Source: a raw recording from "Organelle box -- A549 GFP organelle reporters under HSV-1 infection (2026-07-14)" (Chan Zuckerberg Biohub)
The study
Live A549 human lung adenocarcinoma cells, each well carrying one GFP-tagged organelle marker, are left uninfected or infected with mCherry-tagged herpes simplex virus 1 (HSV-1) at MOI 3 and imaged on a spinning-disk confocal.

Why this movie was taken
It is one of 32 infected fields (wells C1, D1) filmed with this marker, alongside 16 uninfected fields (A1, B1); it was not chosen for what it shows and may be uneventful. Four panels show one field. Top left: GFP-tagged NCLN, an endoplasmic reticulum marker, as a maximum projection that may not span the cells' whole depth. Top right: label-free phase, one plane. Bottom left: the virus's mCherry, which fills infected cells, one plane. Bottom right: Hoechst (DNA), one plane. 0.351 µm per pixel. Seven frames, at 0, 3, 6, 9, 12, 15 and 18 h after virus was added; cells can move, divide or detach unseen between frames. Fluorescence is shown at fixed contrast with gamma 0.7, and the brightest parts can saturate. No correction for bleaching, drift or focus was added.

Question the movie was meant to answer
None is stated for this field; as a recording, it allows one to ask whether the ER marker, cell shape, nuclear DNA stain and viral mCherry signal change over 18 h after virus is added, and when.

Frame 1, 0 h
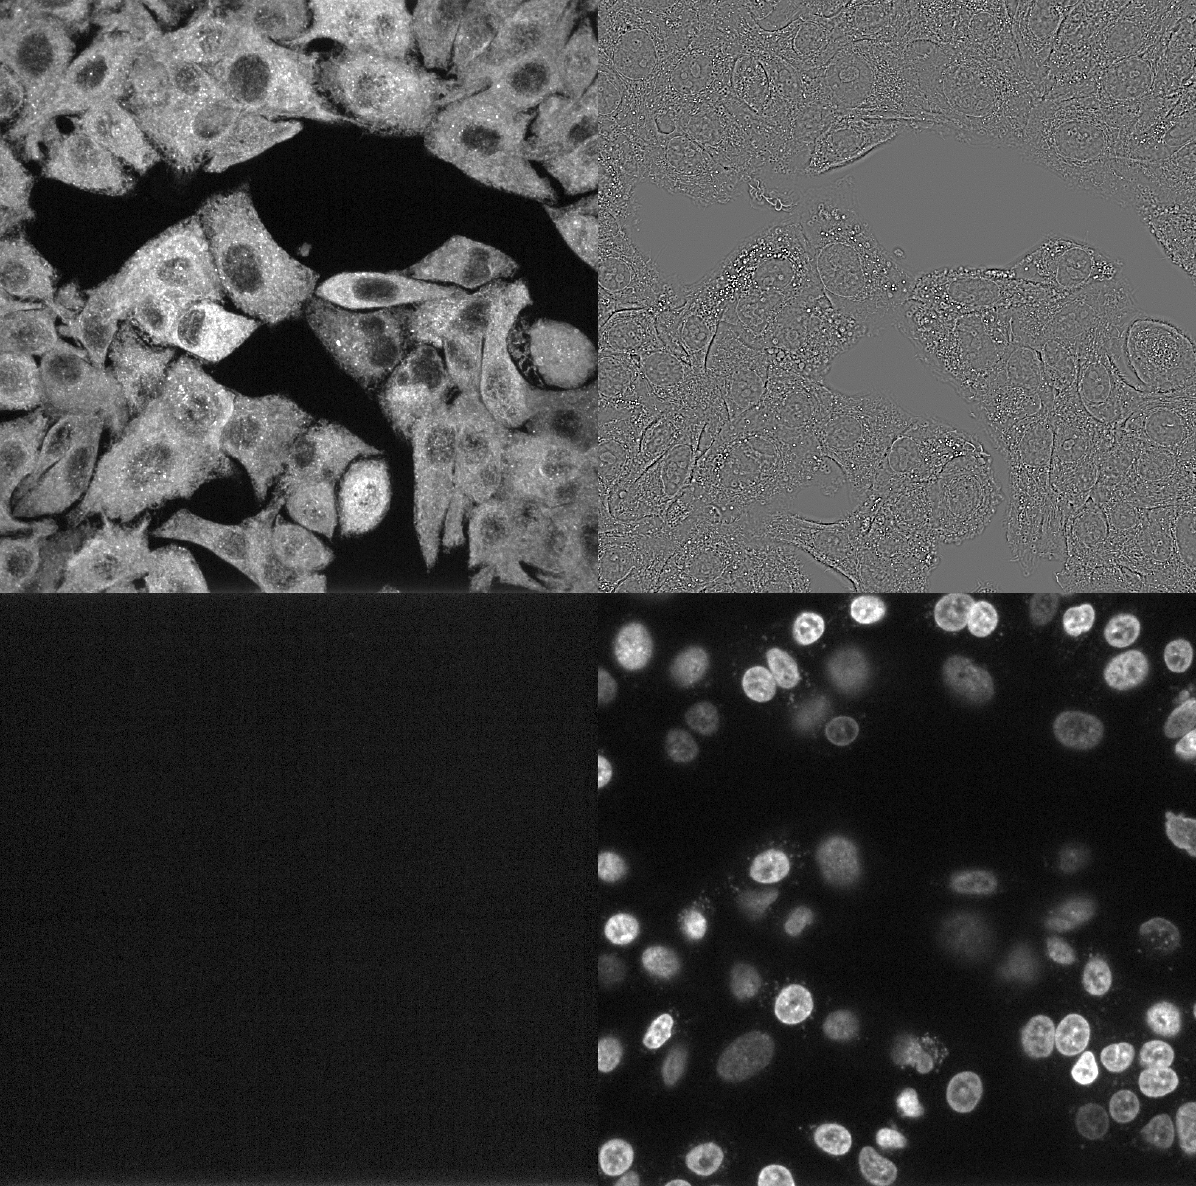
These A549 cells are lung-derived epithelial cells growing as a patchy, sub-confluent sheet, and at 0 h they look like a culture that infection has not yet altered. NCLN (nicalin) is an ER membrane protein that, in other work, belongs to a complex helping multipass membrane proteins insert at the translocon. Here it fills each cell's cytoplasm out to the thin edges and leaves the nucleus darker, as expected of an ER spread through the whole cell. Its level varies between neighbours, probably reflecting differences in expression and cell thickness, and some cells carry small bright puncta of unknown identity.

HSV-1 is known to fuse with the cell, send its capsid to a nuclear pore and replicate its DNA in the nucleus, while the ER makes its envelope glycoproteins. The experiment can therefore show whether the ER, chromatin and cell shape change as viral genes switch on. No cell yet shows mCherry above background, which fits the time needed for entry and expression but cannot show which cells have taken up virus.

Most cells are flat and spread against their neighbours, with oval nuclei and mottled chromatin. A few are already rounded, and one nucleus looks irregular among scattered Hoechst specks, so rounding or an abnormal nucleus alone will not prove infection later.

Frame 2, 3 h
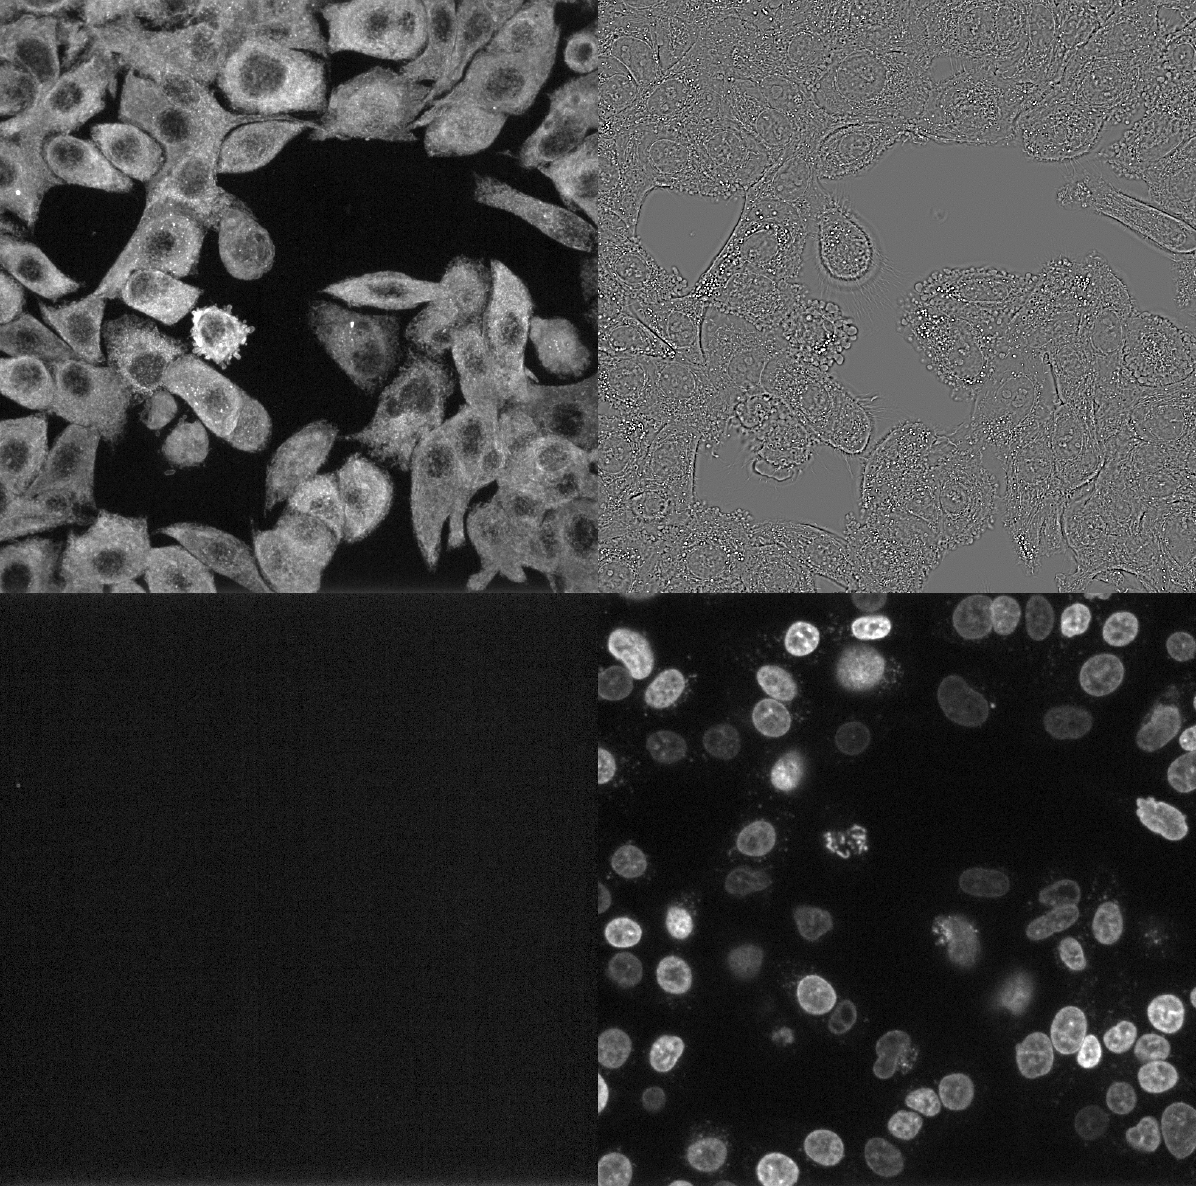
By 3 h the cells have begun to retract, drawing in their margins and becoming more compact, especially beside the gaps, while NCLN still fills the cytoplasm around dark nuclei. The ER is therefore being reshaped with the cell, with no clear sign of its own collapse. NCLN-covered area falls from about 77 to 71% of the field, whereas three uninfected fields gained 4–7 points, so retraction goes with virus treatment. No cell has detectable mCherry, so early HSV-1 signalling to actin and adhesion is possible, as is a response to the inoculum itself.

Two dim nuclei already have Hoechst drawn to the rim around emptied interiors. These could be early replication compartments in cells whose reporter is not yet visible, though each is seen in one plane.

One rounded cell at the gap edge has thread-like condensed chromosomes and fine retraction fibres, so it has entered mitosis. Its neighbour is different: it is shrunken and covered in blebs, with concentrated NCLN and a single intact nucleus. This suggests strong cortical contraction or early injury, but not proven apoptosis. Two small rounded bodies nearby also bleb and show little Hoechst; the plane may only graze their nuclei, so this does not show that they are dying.

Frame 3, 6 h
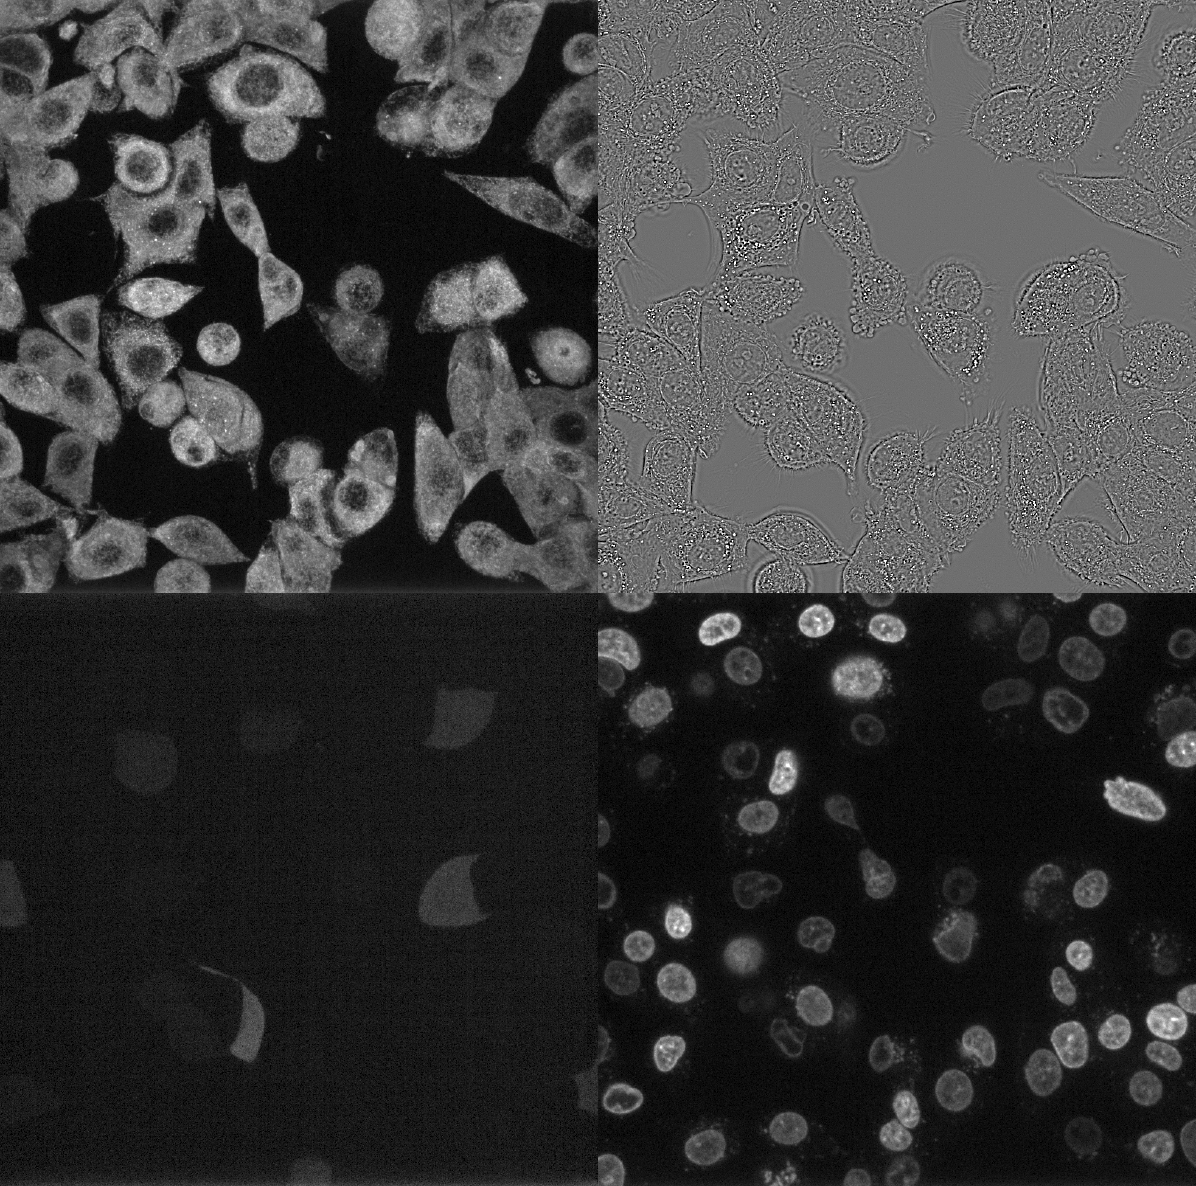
The first infected cells have now made enough viral mCherry to cross detection. It fills about a dozen scattered cells unevenly, consistent with different entry or expression timing; with a common inoculation protocol, onset is known to vary by more than 3 h between cells (PMC5671993). The remaining cells are not proven uninfected. A few positive cells, including a rounded one, have nuclei with Hoechst drawn to the rim and a dimmer interior, and so do some cells at or below detection. This suggests viral replication compartments are displacing host chromatin, as HSV-1 is known to do (PMC6832731), before much reporter accumulates, though these are single-plane views.

Retraction has widened the gaps and left fine fibres, with NCLN-covered area down to about 60% while uninfected fields kept spreading. It includes many mCherry-negative cells, which may be infected below detection or reacting to the inoculum or to infected neighbours. NCLN becomes compact as cells round, with no distinct ER rearrangement specific to positive cells.

The earlier mitotic cell has probably divided into two still-linked daughters; their nuclei taper toward each other, suggesting a chromatin bridge. Another rounded cell contains condensed chromosomes. The blebbing neighbour's NCLN-filled body is now round, but phase shows it still blebs, with an intact nucleus. The two small rounded bodies are living cells: both carry faint mCherry, and one shows a folded Hoechst rim.

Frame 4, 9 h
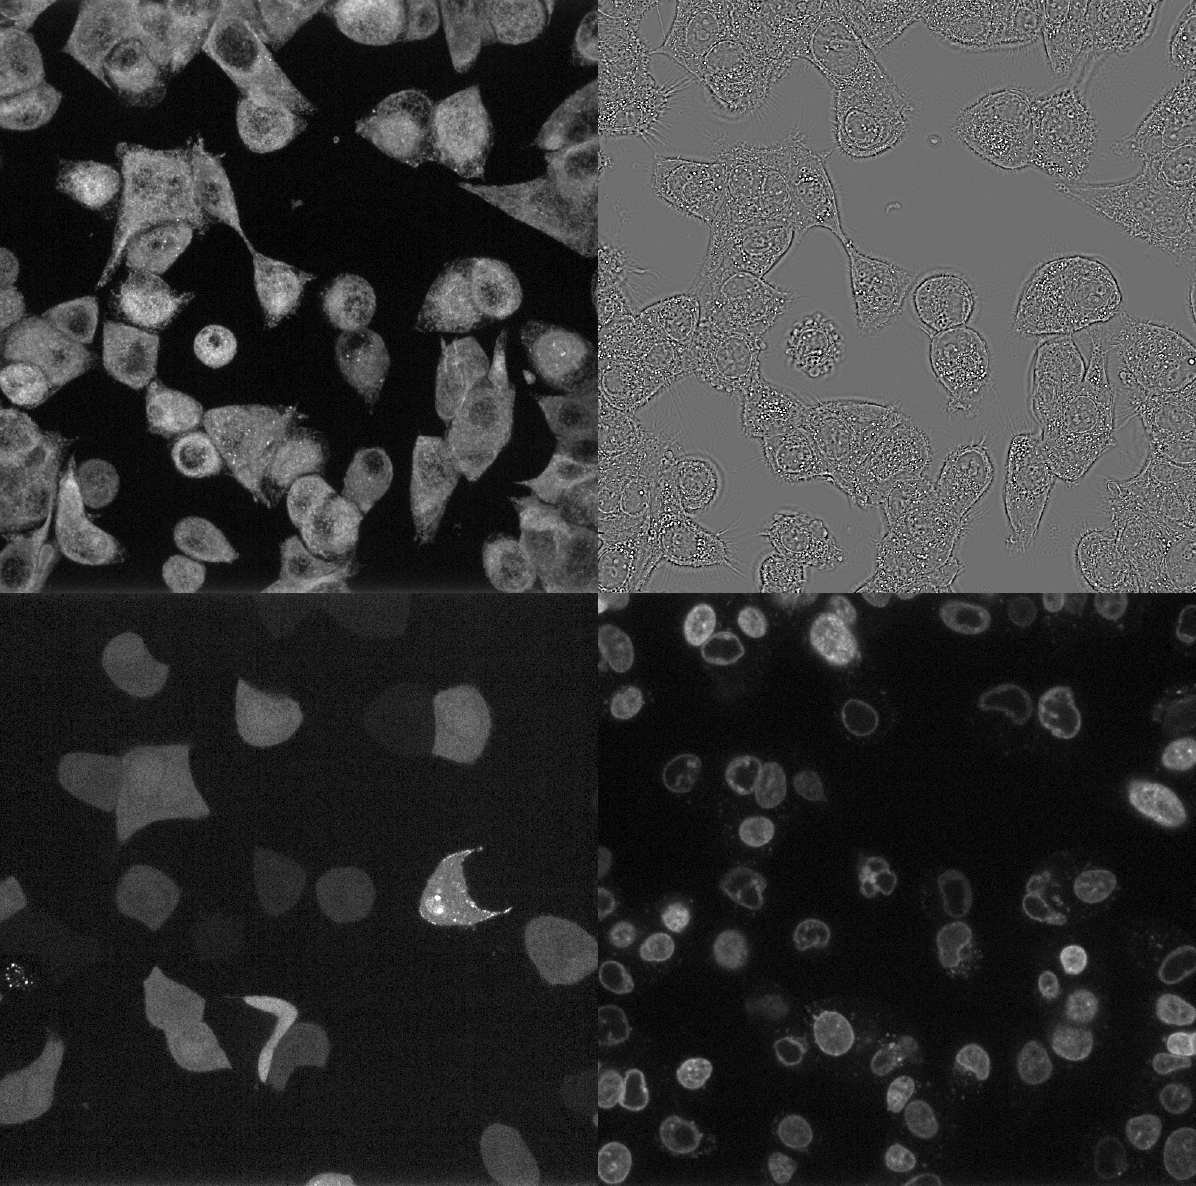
By 9 h viral gene expression has spread through the field: mCherry-filled area has risen from about 5 to 20% of it, and already-positive cells are brighter. The wide range of levels fits staggered entry or expression from the original inoculum; these frames cannot distinguish that from early cell-to-cell spread.

One infected cell has probably fused with its neighbour. At 6 h a sharp border separated the positive rounded cell from a negative one; now one flat, evenly mCherry-filled body holds both nuclei. One nucleus has an emptied interior while the other stays textured.

Several other positive cells have Hoechst confined to a thin or crescent-shaped rim around a dim interior, supporting growing replication compartments that push host chromatin outward. One crescent-shaped infected cell has gained mCherry puncta; the largest lie within a Hoechst-rimmed nuclear body, while smaller ones line its margin. A cell at the field edge has mCherry only as foci inside its rimmed nucleus, perhaps assemblies of tagged viral protein.

Rounding remains a poor proxy for reporter level, since a cell without evident mCherry has contracted. NCLN is still cytoplasmic without collapse; fainter nuclear shadows may reflect overlying ER in the projection.

The probable daughters still share a thin cytoplasmic tether, but no Hoechst bridge is visible. The small sphere is still blebbed and is just crossing mCherry detection.

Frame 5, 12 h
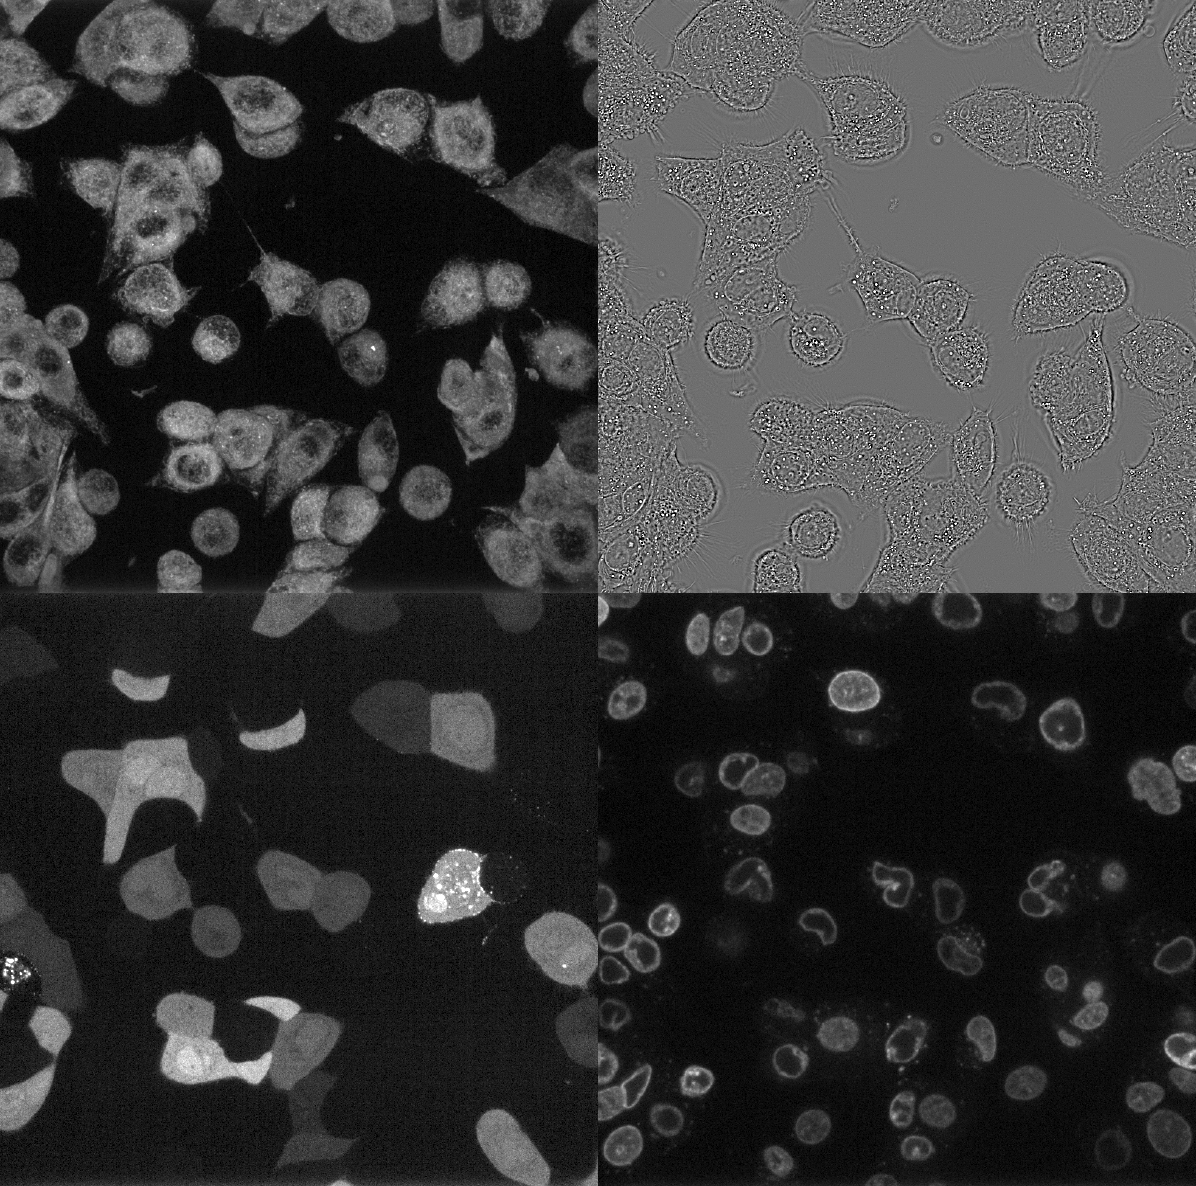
By 12 h viral expression is still rising: most established infected cells contain more mCherry, and newly positive ones have appeared. Several now concentrate it in the nucleus, including both nuclei of the probable fused cell, suggesting nuclear retention of the tagged product or a shift in what carries the tag. Chromatin remodelling continues beside this, with rim-like, indented nuclei in many positive cells; the fused cell's second nucleus stays textured, so shared cytoplasm has not been enough to empty it.

Some mCherry crescents mark where dark neighbours have moved against or over infected cells; in one plane, this can make an infected cell look smaller than it is. One such neighbour has a textured nucleus. The other's outline contains a textured nucleus and a nearly complete Hoechst ring, so chromatin may be remodelled there before mCherry is detectable. The punctate infected cell has gained more puncta, plus specks along its margin and beside its neighbour, perhaps vesicles, membrane-associated viral protein or shed material; its largest mass lies inside a Hoechst-rimmed body and is nuclear. The edge cell's nuclear foci have also grown.

The formerly blebbing sphere has smoothed and become clearly mCherry-positive, so it probably remains alive and synthesizing protein. Elsewhere a negative cell has rounded on fine retraction fibres, so rounding does not require visible reporter. The tether has thinned to a thread, while NCLN remains cytoplasmic without collapse.

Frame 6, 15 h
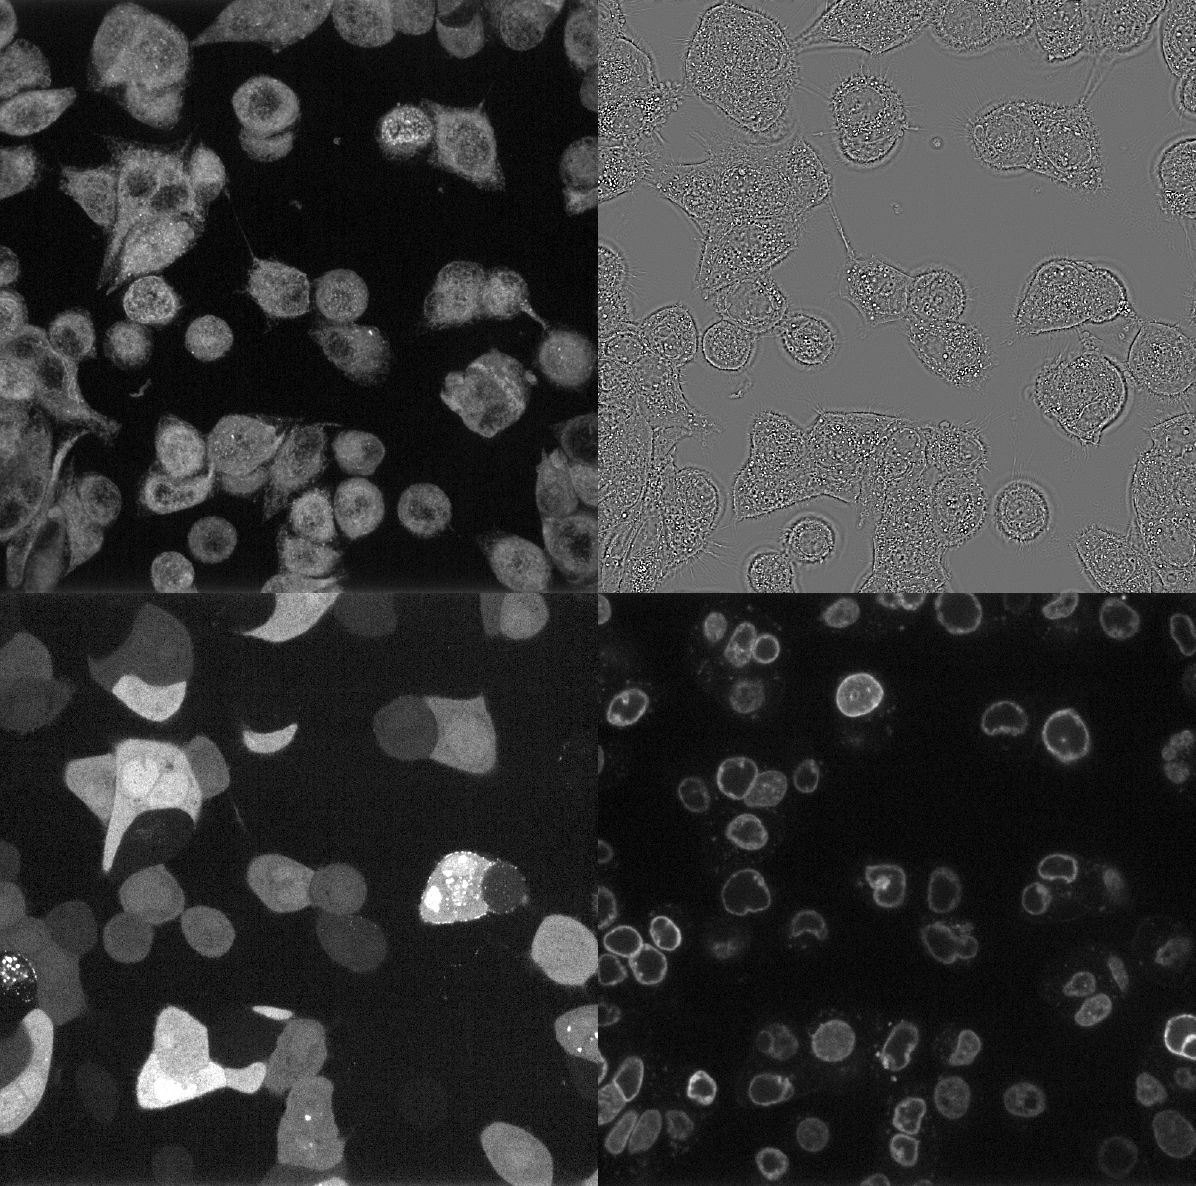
Viral expression is reaching cells that were dark at 12 h. Weak mCherry now fills several of them, including the neighbour overlying one crescent-shaped infected cell, in which one nucleus was already a Hoechst ring, and the cell beside the punctate one. Late expression from the inoculum and spread from infected neighbours both fit, but the earlier ring favours late expression in the first. The neighbour over the other crescent stays negative, with textured chromatin and no emptied interior, so contact alone has not produced detectable expression.

Established infections keep advancing: mCherry rises in the brightest clusters, and more nuclei are reduced to thin Hoechst rims or caps, consistent with expanding replication compartments. In the punctate cell, the two largest masses now fill Hoechst-rimmed bodies, so they are nuclear mCherry, among smaller cytoplasmic puncta.

One weakly positive, previously spread cell has collapsed into a sphere beside its still-spread neighbour. Its NCLN is denser and coarser, as in another rounded positive cell with a large Hoechst ring. This is probably ER packed into less volume around a swollen nucleus, though ER reorganization is possible. Several mCherry-negative cells have also contracted, including a group drawn into one ball, so rounding does not require visible reporter. Uninfected fields are still spreading, so these cells are probably responding to infection in the culture, if not infected themselves. The thin tether persists.

